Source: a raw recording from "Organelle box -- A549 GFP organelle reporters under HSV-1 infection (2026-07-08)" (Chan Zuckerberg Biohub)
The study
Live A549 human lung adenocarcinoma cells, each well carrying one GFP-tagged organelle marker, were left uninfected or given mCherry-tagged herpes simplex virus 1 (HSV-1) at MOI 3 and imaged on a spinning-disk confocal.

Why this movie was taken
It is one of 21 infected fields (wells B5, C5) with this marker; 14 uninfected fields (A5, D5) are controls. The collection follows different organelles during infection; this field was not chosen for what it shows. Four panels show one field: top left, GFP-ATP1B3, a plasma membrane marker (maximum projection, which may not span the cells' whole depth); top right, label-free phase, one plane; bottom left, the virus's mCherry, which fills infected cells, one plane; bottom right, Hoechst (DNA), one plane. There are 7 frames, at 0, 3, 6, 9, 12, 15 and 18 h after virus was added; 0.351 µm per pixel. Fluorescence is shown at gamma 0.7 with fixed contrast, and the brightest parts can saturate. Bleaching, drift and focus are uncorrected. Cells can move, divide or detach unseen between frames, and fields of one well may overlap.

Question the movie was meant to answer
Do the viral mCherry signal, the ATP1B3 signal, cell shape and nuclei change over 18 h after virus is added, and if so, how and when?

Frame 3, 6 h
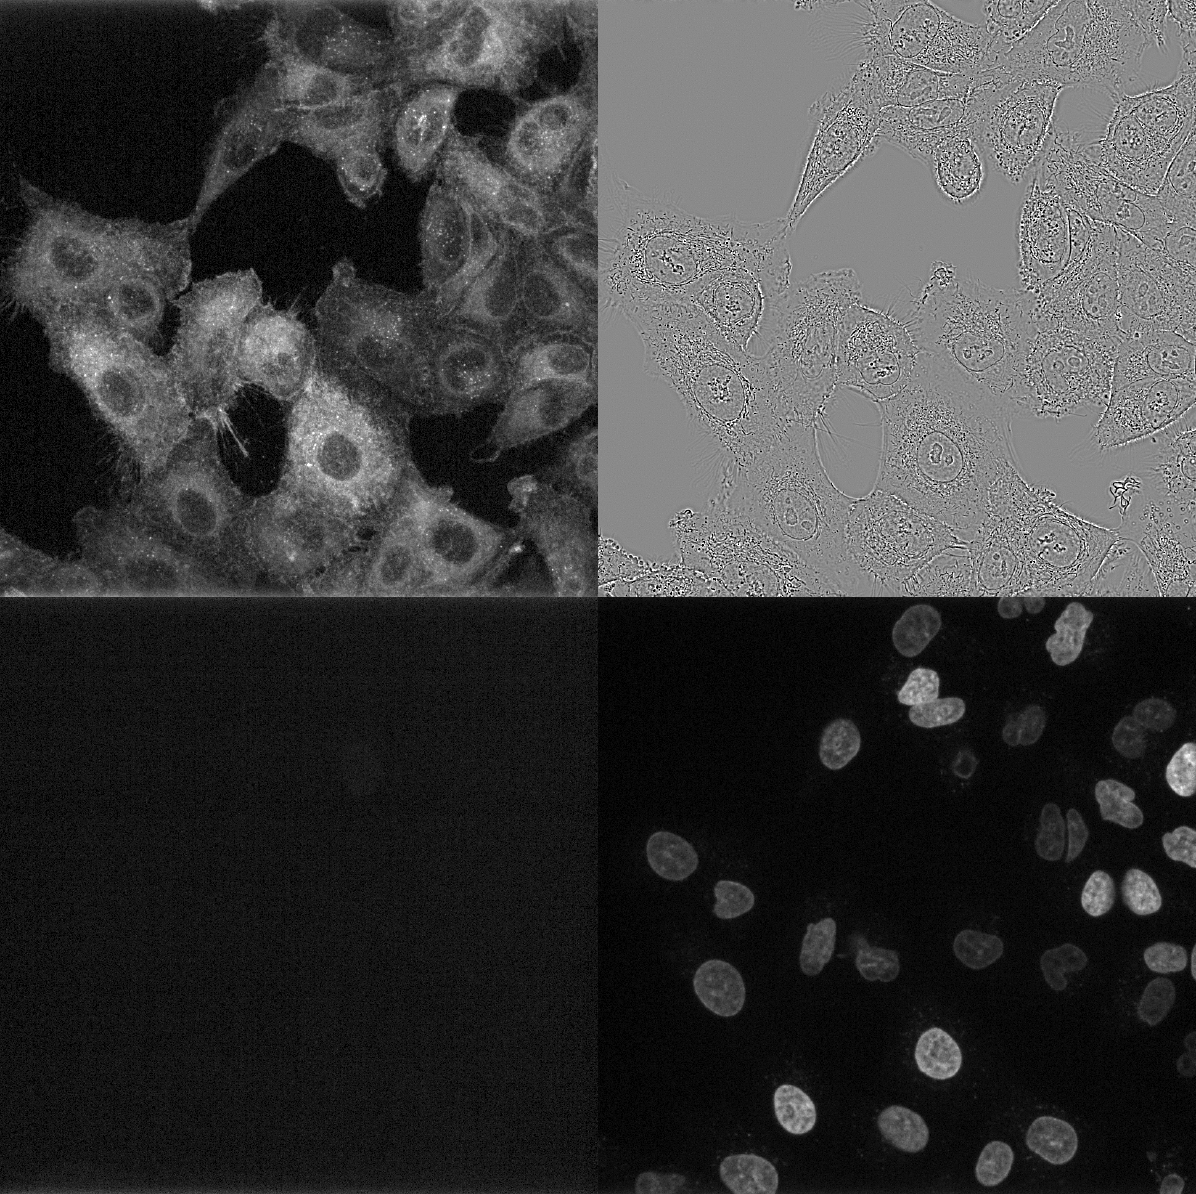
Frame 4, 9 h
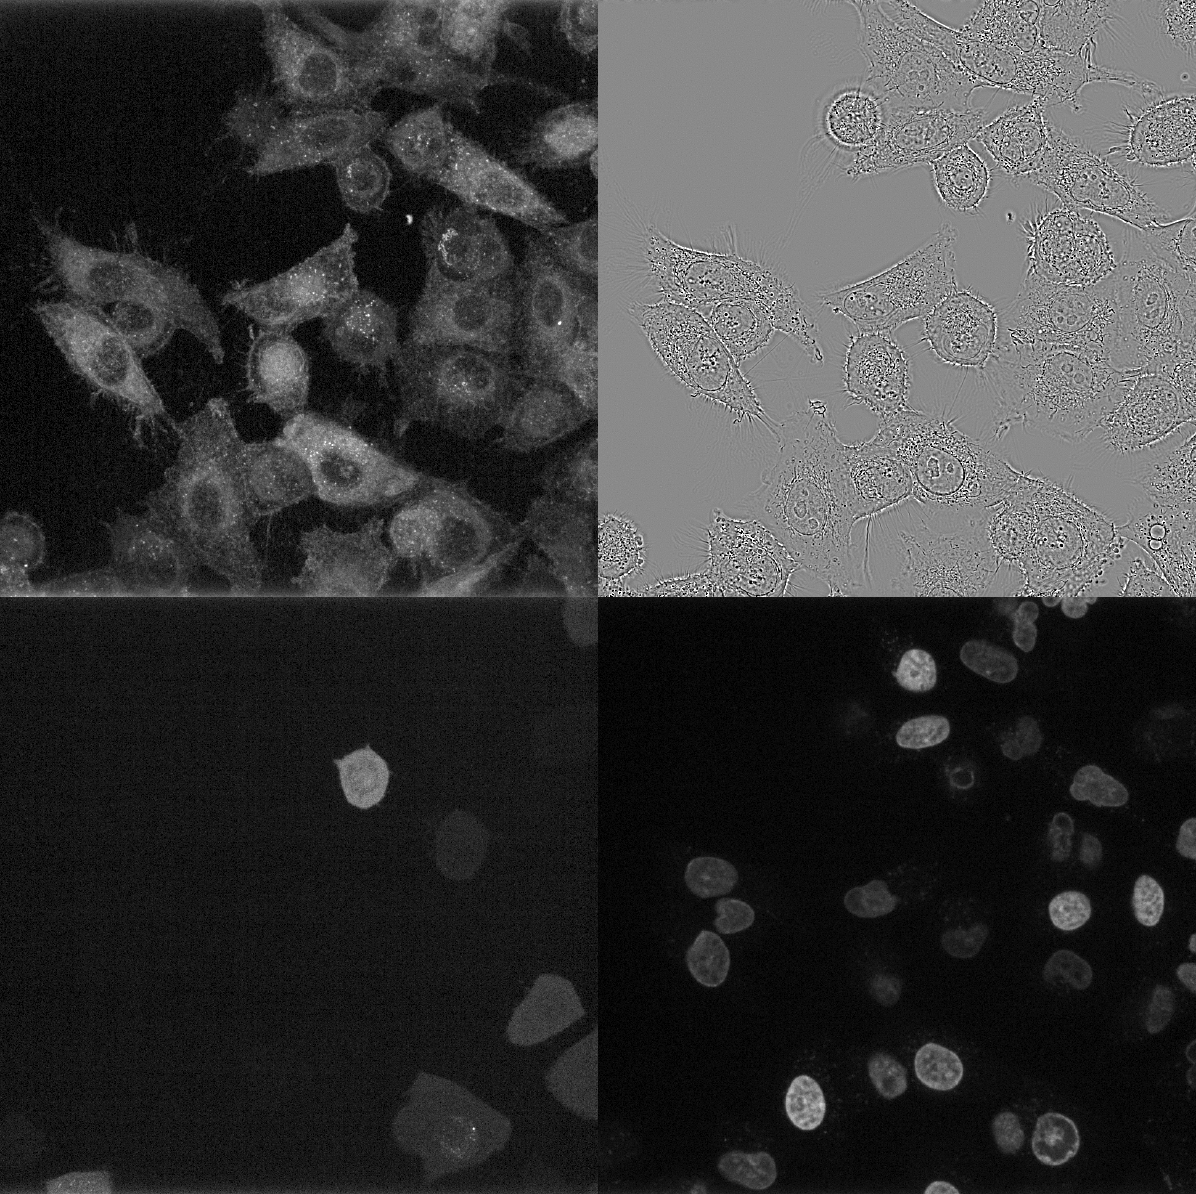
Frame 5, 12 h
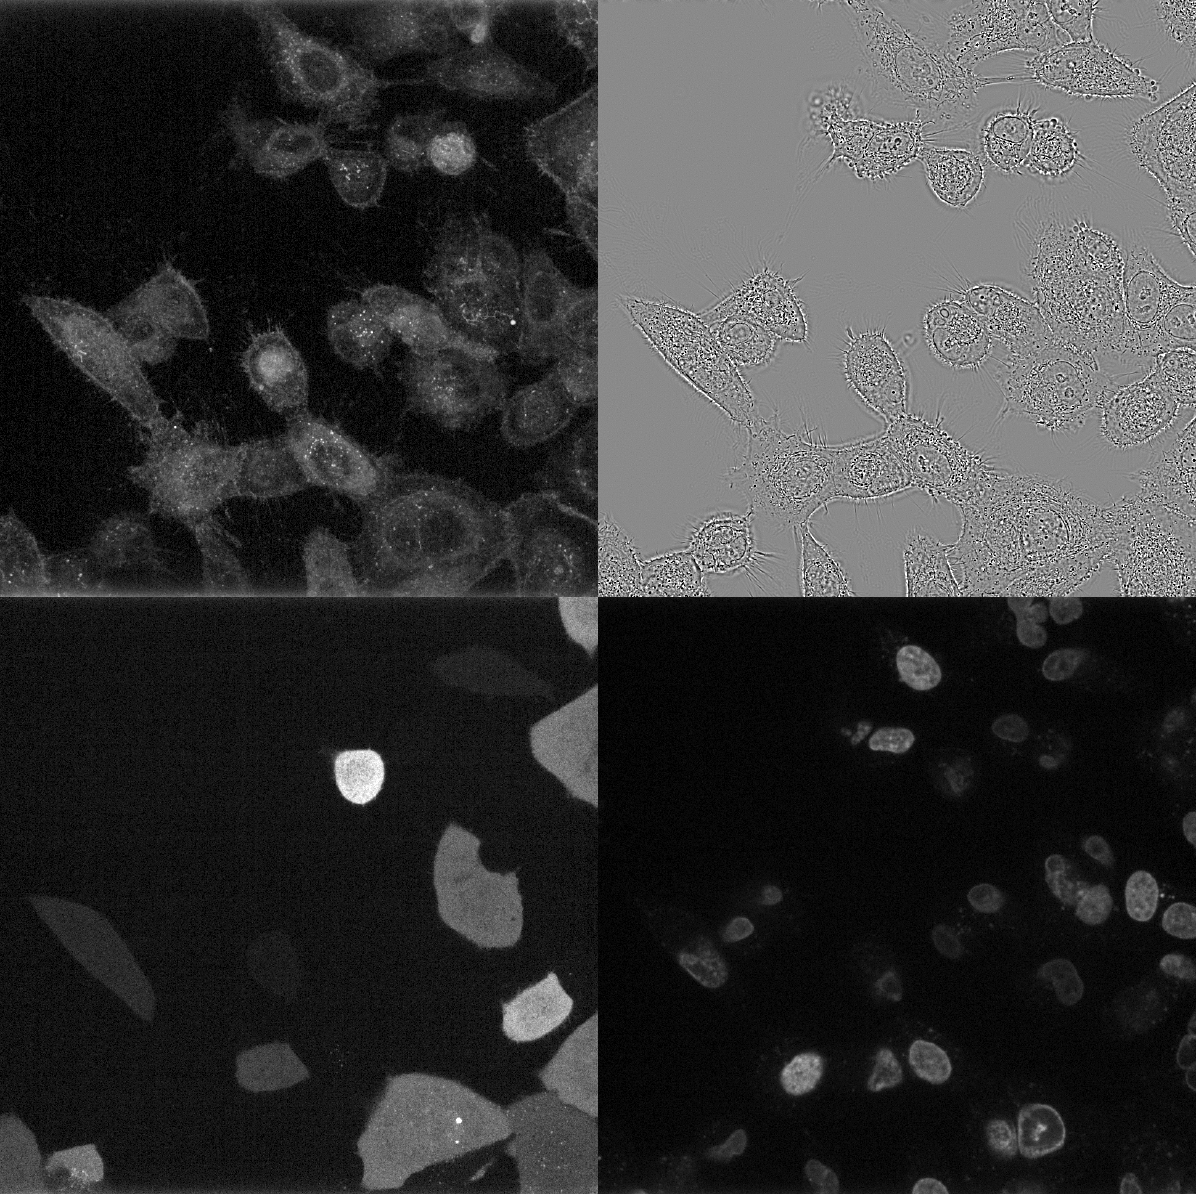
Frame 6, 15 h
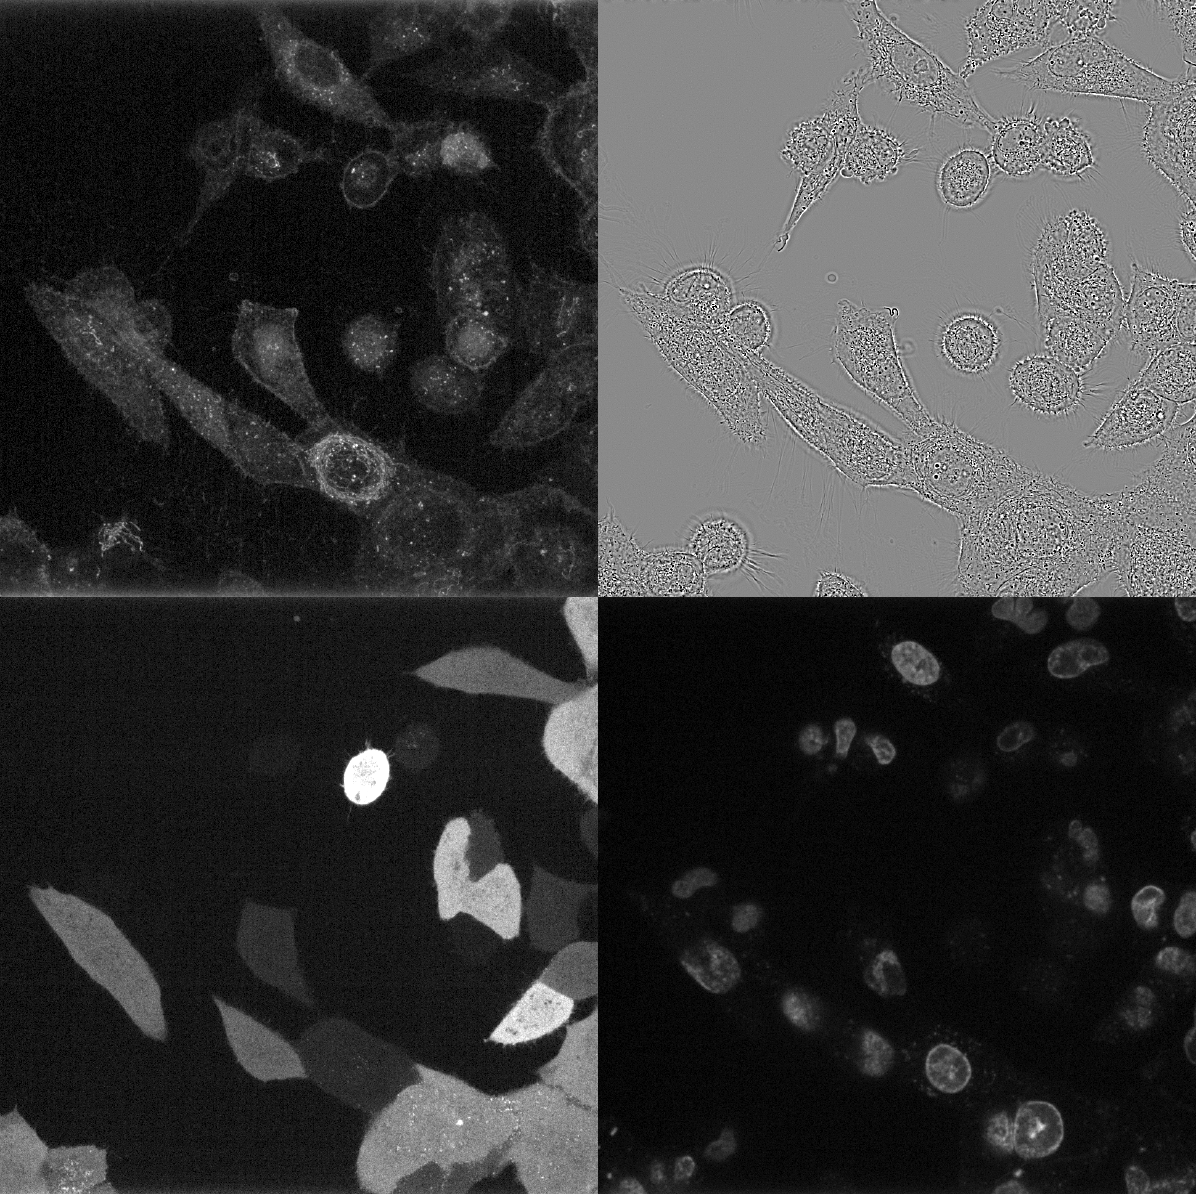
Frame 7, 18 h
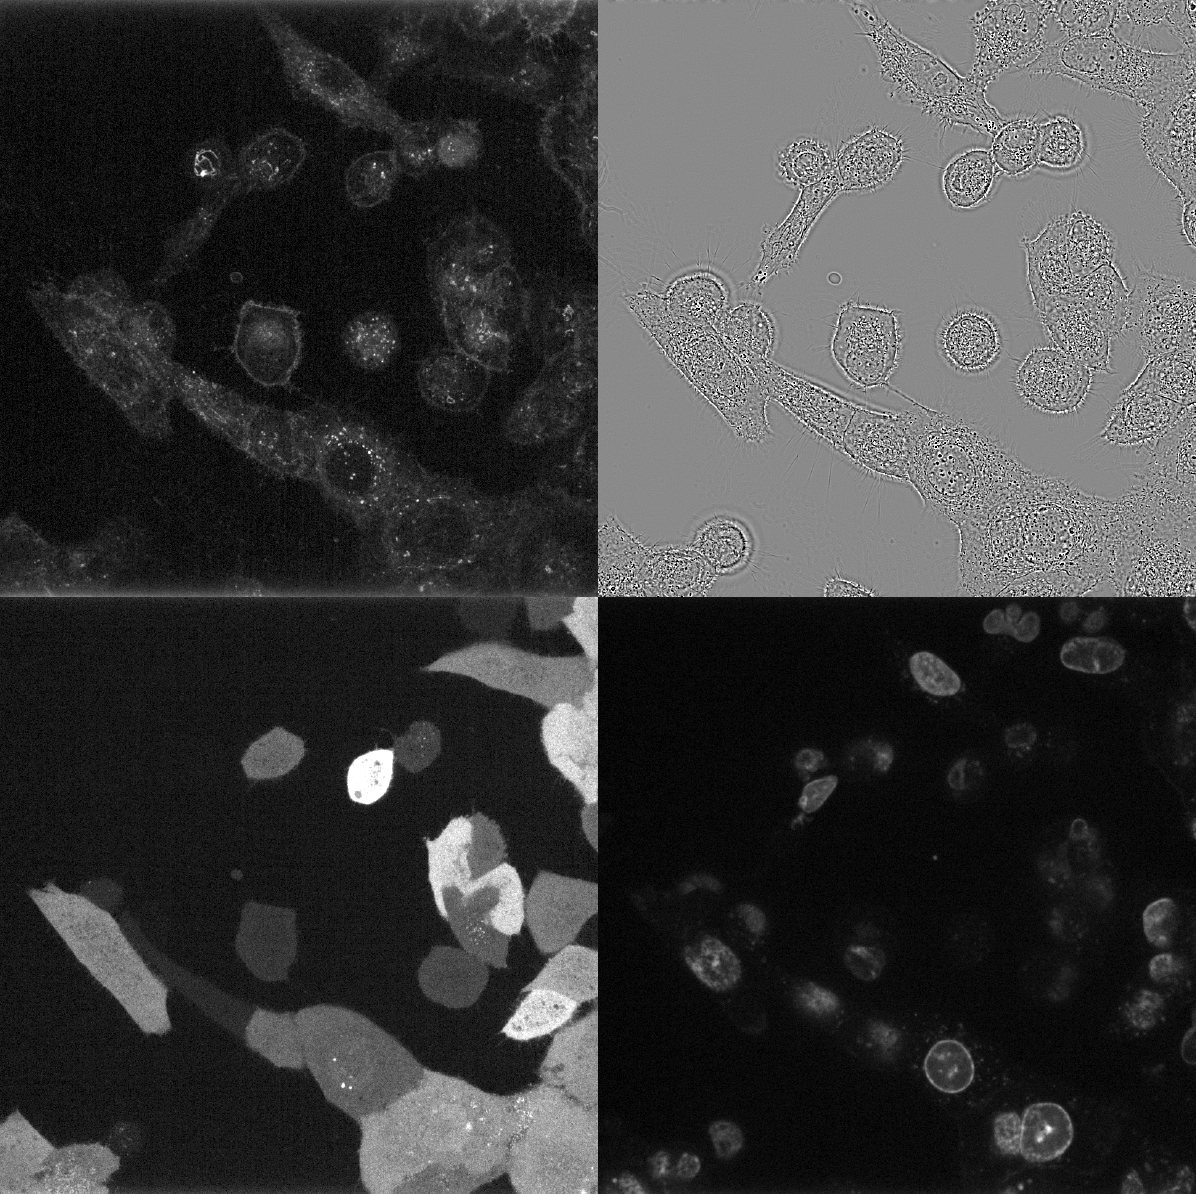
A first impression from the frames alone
ATP1B3 threads and coils appear transiently, in cells that are mCherry-dark or only weakly positive. Seen: ATP1B3 gathers into bright curved threads or coils in different cells at different times. These cells are mCherry-dark or weak: dark at 6 h (narrowed upper cell) and 18 h (small upper-left cell), weak at 9 h (right cluster), and at most weak in the lower-left cell at 15 h. The brightest mCherry cells mostly carry separate puncta. The lower-left tangle is gone from view by 18 h, when faint mCherry seems to be present there. Established: HSV-1 reorganises Golgi and endosomal membranes, and these compartments can tubulate when coat or fission machinery is disturbed. Inference: tubulation may be a short early step before or around reporter onset that then breaks into puncta. That would make the marker's shape an earlier sign of infection than mCherry. Only a few cells show it, and the sampling is every 3 h.

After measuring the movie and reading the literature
Membrane threads near herpes reporter onset
In four films of herpes-infected lung cells, a cell-surface protein gathers into bright internal threads in a minority of cells, in 7 of 10 followed cells within three hours of the virus's red reporter first showing, but strongly infected cells have threads too, so they are not a proven earlier sign than the reporter.

What cannot be settled comes first. There is no second organelle marker, no early viral stain and only one frame per 3 h, so the compartment, the cause and the thread-to-puncta conversion are untested. No automatic detector separated infected from uninfected fields: each missed injected threads or fired equally on control texture.

In uninfected A549 cells GFP-ATP1B3 lies at cell borders and in a diffuse or granular haze around the nucleus. In the infected field the haze fades and some cells show bright threads, coils or a perinuclear mesh. All four places named by the reader hold such structures, though the 6 h one is only a short strip. Local peak brightness clearly rose in 3 of 7 cells measured, slightly in 3, and fell in 1, so unmasking may contribute.

Threads recur in three of three other infected fields and were not seen in two uninfected ones. In 408 shuffled crops scored without mCherry, definite threads were in 17 of 310 infected and 0 of 98 uninfected. Nine of the 17 came from the discovery movie; without it the contrast is 8 of 237 against 0 of 98, which is weak.

The claim that thread cells are mCherry-dark or weak is not upheld: 3 of 199 dark and 14 of 111 positive infected crops had threads (time-stratified p=0.009), including 4 of 37 of the brightest class. Brighter haze in dark cells may hide some.

Tracking supports a narrower idea. In 7 of 10 thread cells followed, threads lie within one frame of first detectable mCherry; one strip came about 9 h before, and two cells were still dark at the end. Threads clearly preceded mCherry in one cell, less certainly in a second. In 4 of 8 cells with a later frame, puncta or a broken mesh followed next; the clearest goes from diffuse to mesh to puncta as mCherry goes 3, 20, 74. In two cells threads outlast a frame into strong mCherry, and one tangle vanishes. The cells were chosen for having threads, and chance alignment was not tested.

Could the imaging make this? Maximum projection can overlay folds from different depths into a mesh and can lose a rounding cell, which may explain the vanished tangle. The single mCherry plane can miss a cell and make it look dark. It is less likely to create the sharp coils.

The nearest paper opened, PMC7948757, shows juxtanuclear endosome and Golgi gathering, then fragmentation, in HSV-1-infected fibroblasts; PMC8262985 shows recycling-endosome tubules in infected CHMP4C-depleted cells. What remains new is ATP1B3 as cargo, its thread form and rough timing. A search limited to openly licensed papers found no report of it.

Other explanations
1) Threads reliably precede mCherry and are an earlier marker (about 10%). For: 2 of 8 cells with observed onset (15 h tangle; 6 h strip, identity less sure). Against: 6 of 8 already had mCherry in the thread frame; the blind score favours positive cells. Caution: haze is brighter in dark cells and could hide threads there; the automatic injection tests show lower recovery on bright haze.
2) Unmasking of ordinary Golgi/recycling membrane as diffuse GFP fades (about 15% as sole cause; probable contributor). For: medians fall; peak rises are only slight in 3 of 7 cells and absent in 1; brighter controls could mask faint threads. Against: clear absolute rise in 3 of 7; 5 of 6 injected thread patterns are plain to my unblinded eye in one control frame, the sixth (6 h strip) faint.
3) General stress, rounding or dying cells (about 15%, higher for the two still dark at 18 h). For: several thread cells are small or rounded. Against: the mesh and left cells are spread. Not tested with a non-viral stress.
4) Filopodia, ruffles, folds or debris (under 5% for the main cases). They fill the automatic hit list, but coils and mesh are perinuclear.
5) For the 15 h tangle alone, loss from the imaged depth rather than true disappearance (about 30%).

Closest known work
Nearest: PMC7948757 (opened). Dual-reporter HSV-1 in human fibroblasts, MOI 3: Golgi compacts, early endosomes gather juxtanuclearly at stages 2-3, then Golgi/TGN compartments fragment at stage 4; live gM compartments last 1.5-5.5 h (mean 3.5 h) before fragmenting. Same: gathering then fragmentation, staged by reporter. Differs: Golgi, TGN46, Rab4a, EEA1, gC and gM, not ATP1B3; passages read describe compact compartments and fragments, not coils; fibroblasts, not A549.
PMC8262985 (opened): HSV-1 uses recycling endocytic membranes; long transferrin-receptor tubules in about 25% of CHMP4C-depleted infected HeLa cells. Same: tubules carrying a surface protein. Differs: needs CHMP4C depletion, fixed at 12 h, no reporter timing.
PMC7539533 (opened): HSV-1 surface proteomics; passages read do not describe ATP1B3 threads.
Abstract only: PMC4345966, PMC5572415, PMC11445146.
Left as new: ATP1B3 as the cargo, its thread/coil/mesh form without depletion, and its rough timing to reporter onset.

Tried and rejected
Relative-contrast ridge detector: many infected hits are filopodia, cell edges or one very bright vesicle-filled mCherry-dark cell. Its apparent control difference was rejected because infected threads injected into controls were recovered only 0-8 of 24 times. Noise-scaled perinuclear detector: at k=2.5 it recovered 8-16 of 18 but counted 6-22 objects per control frame v 5-24 per infected frame; at k=3.5 it recovered 0-12 of 18 and counted 0-8 v 0-8. Neither separates infected from uninfected, so no automatic measurement confirms the difference; it rests on visual and blind scoring. I was the only scorer, had already seen some cells, and infected crops can be recognised by their dim haze. A first mCherry display threshold (60) hid weak signal and was replaced. 23 further 'possible' thread crops, all infected, are not used for the main claim (definite plus possible 40/310 v 0/98).

